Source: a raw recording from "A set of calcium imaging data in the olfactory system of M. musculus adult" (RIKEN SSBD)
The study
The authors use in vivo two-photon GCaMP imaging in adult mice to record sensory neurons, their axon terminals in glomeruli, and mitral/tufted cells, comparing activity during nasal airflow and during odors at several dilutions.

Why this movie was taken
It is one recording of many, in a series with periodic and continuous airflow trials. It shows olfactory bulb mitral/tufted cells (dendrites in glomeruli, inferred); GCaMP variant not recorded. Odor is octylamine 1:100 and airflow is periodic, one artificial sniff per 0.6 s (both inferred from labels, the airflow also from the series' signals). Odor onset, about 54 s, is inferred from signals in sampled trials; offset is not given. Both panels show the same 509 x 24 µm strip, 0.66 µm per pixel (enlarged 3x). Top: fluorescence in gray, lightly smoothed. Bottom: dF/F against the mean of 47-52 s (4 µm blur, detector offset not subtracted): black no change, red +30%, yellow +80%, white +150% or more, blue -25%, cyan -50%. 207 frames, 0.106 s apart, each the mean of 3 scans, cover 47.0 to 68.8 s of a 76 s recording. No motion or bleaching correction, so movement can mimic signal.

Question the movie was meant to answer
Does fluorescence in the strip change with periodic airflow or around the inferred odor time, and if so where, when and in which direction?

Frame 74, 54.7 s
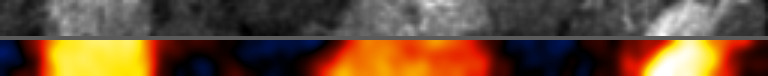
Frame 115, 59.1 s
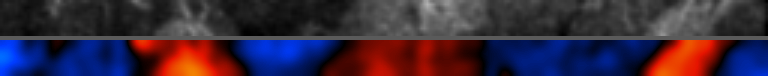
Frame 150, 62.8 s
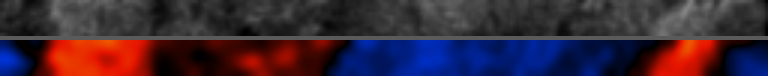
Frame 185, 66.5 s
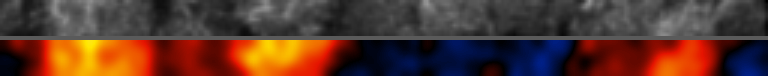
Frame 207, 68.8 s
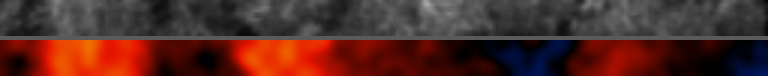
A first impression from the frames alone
Excited for one sniff, silent during odor, active again after it: possibly a receptor driven too hard. Seen: this glomerulus leads the odor response, drops below baseline within about 0.4 s, stays low until about 61 s, then climbs over seconds to about +65% and decays slowly. Established: strong stimulation can push olfactory sensory neurons into depolarisation block, and high-affinity inputs tend to respond earliest. Inference: an octylamine-sensitive receptor may be overdriven at 1:100 and recover its firing only as lingering odor falls through its working range. The late activity would then be a response to residual odor rather than inhibitory rebound, and one cause would cover the early lead, the silence and the slow return. Lateral inhibition followed by release remains an alternative.

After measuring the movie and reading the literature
Smell-response silence depends on how air flows
In one field of one mouse's smell centre, a spot that fired once, fell quiet during a strong odor and lit up afterwards in both pulsed-airflow trials instead answered every odor pulse in both steady-airflow trials and still lit up afterwards, so the late glow does not need the silence, although its cause is untested.

What cannot be settled comes first. No sensory-axon recording, weaker dilution, odor measurement or interleaved airflow trial was available, so the cause is untested. Everything below concerns one glomerulus in one field, with two trials per airflow mode.

The first reader's observation is sound. The left glomerulus brightens at the first odor sniff (+91% on the colour scale), falls below baseline about half a second later, averages -13% during odor, then climbs to +68% and decays slowly. The second periodic trial repeats this, with late time courses correlated at 0.99. It leads both large neighbours in four of four trials, by 0.09-0.18 s on interpolated half-maximum, about one frame. It is suppressed rather than silent: small sniff-locked modulation continues in both periodic trials. Motion, saturation and blur do not explain it, and averaging three scans limits only timing.

The proposed cause was an overdriven receptor. Under continuous airflow, with the same labelled odor and dilution, the first burst has a similar relative peak, but the glomerulus then answers 18 of 18 later pulses in two trials. Under periodic airflow 0 of 18 later sniffs pass the same threshold. Late activity nevertheless follows in all four trials, at +136 to +161% on the gray scale at 63-66 s. Silence is thus not required for late activity, which weakens a single cause joining the two.

Some measurements go against a clean separation. After silence the late rise reaches half-height about half a second later and remains larger after 67 s (+101 and +126% against +85 and +82%). It is sniff-locked weakly in one periodic trial and not in the other. Earliest onset also fits a high-affinity input. Overdrive survives if clean air between pulses protects the receptors and odor lingers in both modes; I put it at about 0.15.

I favour, at about 0.55, two parts: output curtailed during periodic odor by bulb inhibition, perhaps with ordinary adaptation, and a separate slow response after odor whose source is unknown. The nearest paper that I opened, PMC11908152, shows that sensitive mitral/tufted glomeruli often lose output as odor strengthens and explains this by inhibition. PMC5890244 reports an early transient to strong ligands, PMC3578271 occasional offset responses, and PMC7198493 depolarisation silencing in mutant receptor neurons. What is left as new is the dependence of the cutoff on airflow mode in this glomerulus. Trial order is confounded with mode, and the source paper, which may plot these traces, was not found.

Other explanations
1. Sensory depolarisation block at 1:100 with return as odor falls (first reader). For: earliest onset in 4 of 4, fast cutoff, slow return, and later and longer return after silence in 2 of 2. Against: 18 of 18 later pulses answered under continuous flow at the same label, with late activity in 2 of 2 without silence. Rescue: clean air between pulses prevents block, and residual odor gives the late response in both modes. About 0.15, raised from my first draft for the onset and timing evidence.
2. Ordinary sensory adaptation to standing odor, plus residual odor. For: only periodic flow plausibly leaves odor between sniffs. Against: output falls below baseline while G2 grows over the same sniffs (+82 to +154%). About 0.17.
3. Rebound from suppression as sole cause of the late rise. For: a dip precedes the rise in 4 of 4, and the periodic return lasts longer. Against: late rise at 63-66 s is similar after mean odor activity of +93% or -32%. About 0.06.
4. Motion, focus, bleaching, averaging or display. Against: checks as above. About 0.02.
5. Trial order instead of airflow (continuous are files 9-10, periodic 11-12, blocks not interleaved). Against: G1 sniff locking before odor is 14-16% in periodic and 2% in continuous trials, which supports the label but does not undo the confound. About 0.05.

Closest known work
Nearest opened: PMC11908152 (passages read). Mitral/tufted glomeruli in awake mice; nearly half rise then fall with concentration, more so in sensitive glomeruli, explained by intra- and interglomerular inhibition. Same: loss of output without sensory block. Differs: concentration series, no match for post-odor or rebound terms. Left as new: one glomerulus whose cutoff is present under one airflow mode and absent under the other, with late activity in both.
PMC5890244 (passages read): M72 mitral/tufted cells give a stereotyped early transient to their strongest ligand. Differs: first sniff only, spikes.
PMC7198493 (passages read): receptor neurons lacking olfactory marker protein burst then fall silent by depolarisation. Supports the reader's mechanism in kind; differs in being mutant sensory neurons.
PMC3578271 (passages read): OFF responses in 3% of responding juxtaglomerular cells, 2% of glomerular regions.
PMC3027679 (opening of abstract only): nasal flow rate reshapes bulbar odor response in rats.
PMC6325545 and PMC6306510 (openings of abstracts only): sniff rate alters mitral/tufted responses.

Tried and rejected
Dilution test: two guessed file names are not in the list, so no weaker dilution, other odor, blank or sensory-axon recording was examined. Motion: rejected. Neighbour blur: rejected by sub-regions. My first claims that the lead is doubtful and the late signal generally almost tonic were corrected by a check. Stronger drive from imaged neighbours as cause of the suppression: unclear; G4 and G7 means overlap or nearly overlap between modes, G2 is larger in periodic trials (59, 76% against 26, 33%). The search for mitral/tufted OFF responses was refused at the limit, so novelty of the late phase is not established.

